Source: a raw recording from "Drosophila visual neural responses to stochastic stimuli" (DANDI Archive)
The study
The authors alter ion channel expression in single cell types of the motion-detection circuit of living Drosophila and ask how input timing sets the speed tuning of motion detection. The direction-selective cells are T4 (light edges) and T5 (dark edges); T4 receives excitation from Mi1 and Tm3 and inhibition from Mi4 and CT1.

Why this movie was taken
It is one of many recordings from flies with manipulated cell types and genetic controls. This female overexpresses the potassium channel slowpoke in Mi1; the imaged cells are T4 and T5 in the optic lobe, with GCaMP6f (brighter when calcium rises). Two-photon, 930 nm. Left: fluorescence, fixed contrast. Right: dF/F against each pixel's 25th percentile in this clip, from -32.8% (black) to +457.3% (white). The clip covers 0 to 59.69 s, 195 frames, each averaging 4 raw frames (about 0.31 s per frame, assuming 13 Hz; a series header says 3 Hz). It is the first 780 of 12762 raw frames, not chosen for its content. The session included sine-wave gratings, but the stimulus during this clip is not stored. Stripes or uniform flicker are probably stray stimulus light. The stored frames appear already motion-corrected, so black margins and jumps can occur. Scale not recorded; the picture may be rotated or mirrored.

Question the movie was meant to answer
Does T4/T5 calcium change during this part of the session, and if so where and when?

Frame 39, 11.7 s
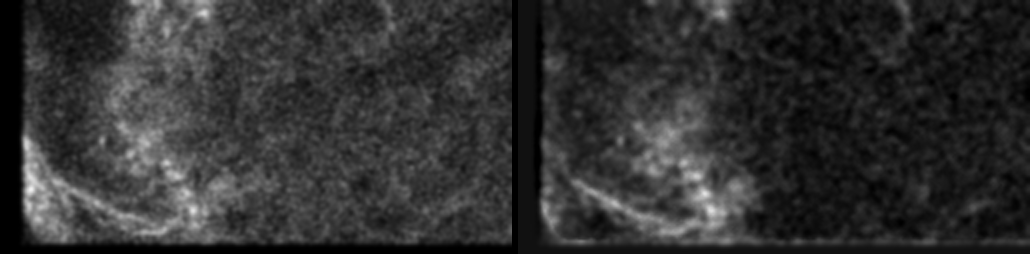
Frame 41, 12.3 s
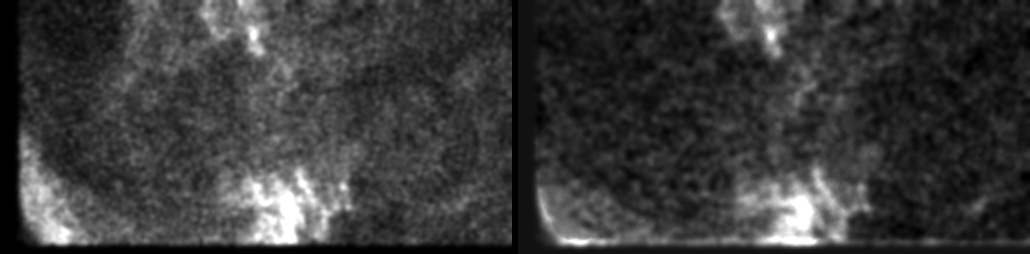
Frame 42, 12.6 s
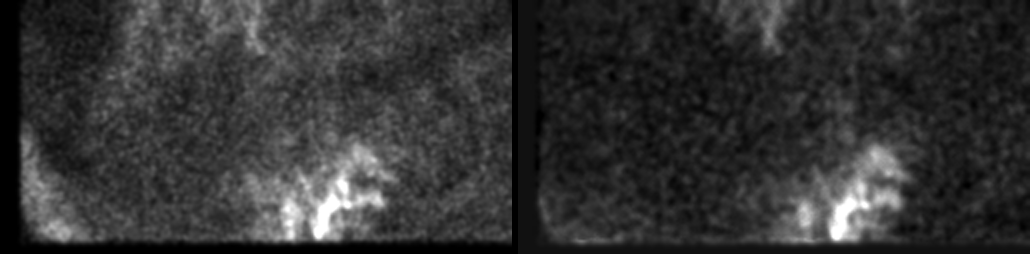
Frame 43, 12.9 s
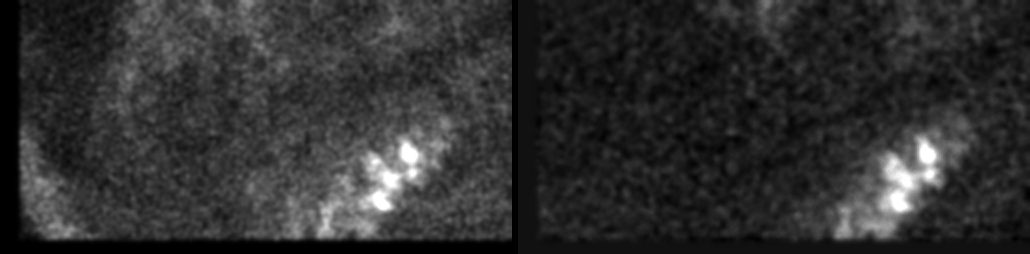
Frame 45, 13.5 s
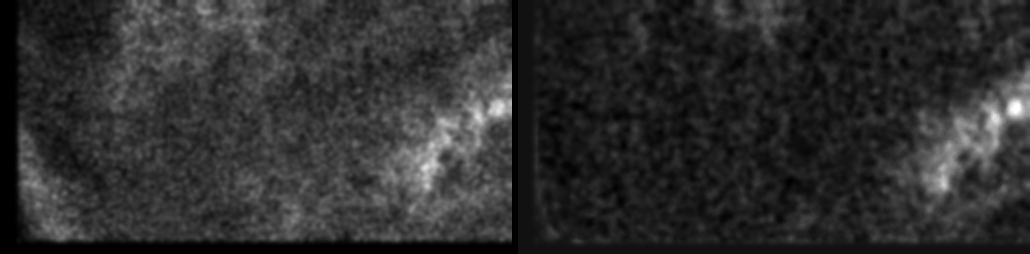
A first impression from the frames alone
Bout onsets look evenly spaced, while sweep starts are not: outward sweeps follow a weak prelude by about 2 s, inward sweeps start at once. Seen: first local responses come at about 8.9, 21.5, 33.2, 45.8 and 58.5 s, which is 11.7 to 12.7 s apart. The two outward sweeps start at the gap border about 2.2 to 2.5 s after their preludes, but the inward sweeps begin at the far edge with the first response. Inference: each onset marks the start of a regular stimulus trial, and the imaged receptive fields lie off-centre on the screen, so an edge reaches them late in one direction and early in the other. The preludes would then be responses to stimulus appearance or to cells elsewhere on the map. This explains the irregular gaps between sweeps and makes the faint neurites at 58.5 s the start of a fifth trial.

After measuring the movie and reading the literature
Moving edges on a 12-second trial clock
In five of six flies the bursts of activity in motion-sensing cells follow the same sequence of sweeps, two one way and then two the other, about 12.3 seconds apart within each direction, most simply because all flies watched the same moving edges, while the faint activity before some sweeps is less consistent.

Three limits come first. No stimulus log is stored, the source paper could not be opened, and this 60 s excerpt holds only four complete sweeps, so the cause is inferred and repetition of the whole cycle is untested. The reader's key measure, the first visible response, is also fragile: gaps are 11.4-13.0 s at z>5 but 9.9-14.1 s at lower thresholds.

T4 and T5 cells form an orderly map of visual space, so an edge crossing the screen should drive a front across the tissue. By eye the faint first responses fall at 8.9-9.2, 21.5, 33.2, 45.5-45.8 and 58.5 s. The outward fronts follow some 2-2.5 s later; the inward fronts start with the first large response.

Timing the front at fixed tissue positions avoids the threshold problem. At one column it passes at 12.40, 24.66, 34.55 and 46.81 s: gaps of 12.26 and 12.27 s within each direction, 9.88 s where direction reverses. Outward plus inward passage times should be constant across the tissue if edges move at equal speed in opposite directions. They are nearly so in all 10 measurable fly-and-pair combinations (p 0.001 in nine, 0.042 in one). Two dark-edge pairs show a residual slope, and sums differ between flies by up to 1.5 s. The implied period is 12.16-12.37 s in 5 of 5 measurable flies; the out-out-in-in order holds in 5 of 6. The sixth recording is too noisy.

This points to a shared visual schedule rather than spontaneous activity or the slowpoke manipulation, since controls show it too. An off-centre map patch explains the uneven sweep starts: fronts lag the background rise by 2.5-3.9 s outward but 0.3-0.8 s inward in three flies. In a fourth they hardly differ (2.9 vs 2.4 s). Background plateaus suggest a light edge then a dark edge in each direction, but polarity is untested.

The prelude is less settled. The first is clear in 3 of 6 flies and the second in 2 of 6. Activity at 57-60 s exceeds the quiet rate in 5 of 6, consistent with a fifth trial, but its map matches the first prelude well in only one fly. Whether it is an edge crossing elsewhere or stimulus appearance cannot be told.

Four-frame averaging limits timing to 0.31 s and cannot create opposite fronts. Drift produces only the bright borders.

Reading position from edge timing is established practice (PMC8769539). What remains is practical: the unlogged opening minute appears to be an edge sequence.

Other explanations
1. Spontaneous or behaviour-driven timing. Against: sweep order shared by 5 of 6 flies, time-course locked in 4 of 5. Under 0.02.
2. Self-generated travelling wave. Against: direction reverses on the same schedule in 5 of 6 flies. Under 0.03.
3. Irregular trials, each sweep starting at trial onset. Against: period 12.16-12.37 s from sums in 5 of 5. For: onset evenness is threshold-dependent, and one fly's delays barely differ by direction. About 0.07.
4. Prelude is a response to stimulus appearance. For: it starts with the background rise. Against: the rise is a ramp of about 2 s and active blocks shift over 8.9-11.1 s. About 0.3.
5. Prelude is chance local activity. For: present in only 3 of 6 (first) and 2 of 6 (second) flies. The map recurs at 57-60 s well in one fly (r 0.71), partly in another (0.52), and poorly in the main clip (0.26) and two others (0.14, -0.29). Against: far above quiet rates where present, e.g. 0.75 vs 0.02 of frames in the main clip. About 0.2.
6. Motion, display or averaging artefact. The bright left and bottom lines are drift borders. Averaging four frames blurs timing to 0.31 s but cannot create opposite-direction fronts in several flies; sweeps are visible in raw fluorescence. Under 0.02.

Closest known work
PMC8769539 (opened) is the nearest: two-photon GCaMP6f in T4/T5 terminals, bright and dark edges at 20 deg/s across the full screen, responses used to pick terminals, receptive-field centres mapped from response timing after a 9.6 deg delay correction. Same: screen position sets response time. Differs: pseudo-random order, another set-up, no account of preludes in the passages read. Left as new: only that this dataset's unlogged opening minute appears decodable as an edge sequence; no new biology.

PMC5047565 (opened): T4/T5 terminal maps for gratings; no edge timing in the passages read.

PMC5582866 (not opened; abstract): T4 ON, T5 OFF, cardinal subtypes.

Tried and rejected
- Onset detection over 12 settings: regularity is not robust.
- Block counts at z>6: failed in rec_15982456 because of black shifted areas; redone with masked blocks.
- Darkest pixels as a stray-light meter: also followed sweeps and drift.
- Hinge fits to background falls: unstable, 21.5-24.3 s and 40.5-48.6 s, so dark-edge trial starts are not independently timed.
- Prelude map versus 57-60 s map: r 0.26 in the main clip, -0.29 to 0.71 in four others.
- Mirrored 'postlude' after inward sweeps: mixed, 0-56 blocks, inconclusive.
- rec_15982486: quiet-period rate 0.70, no use for preludes.
- My first draft called sums identical across flies; they differ by up to 1.5 s.

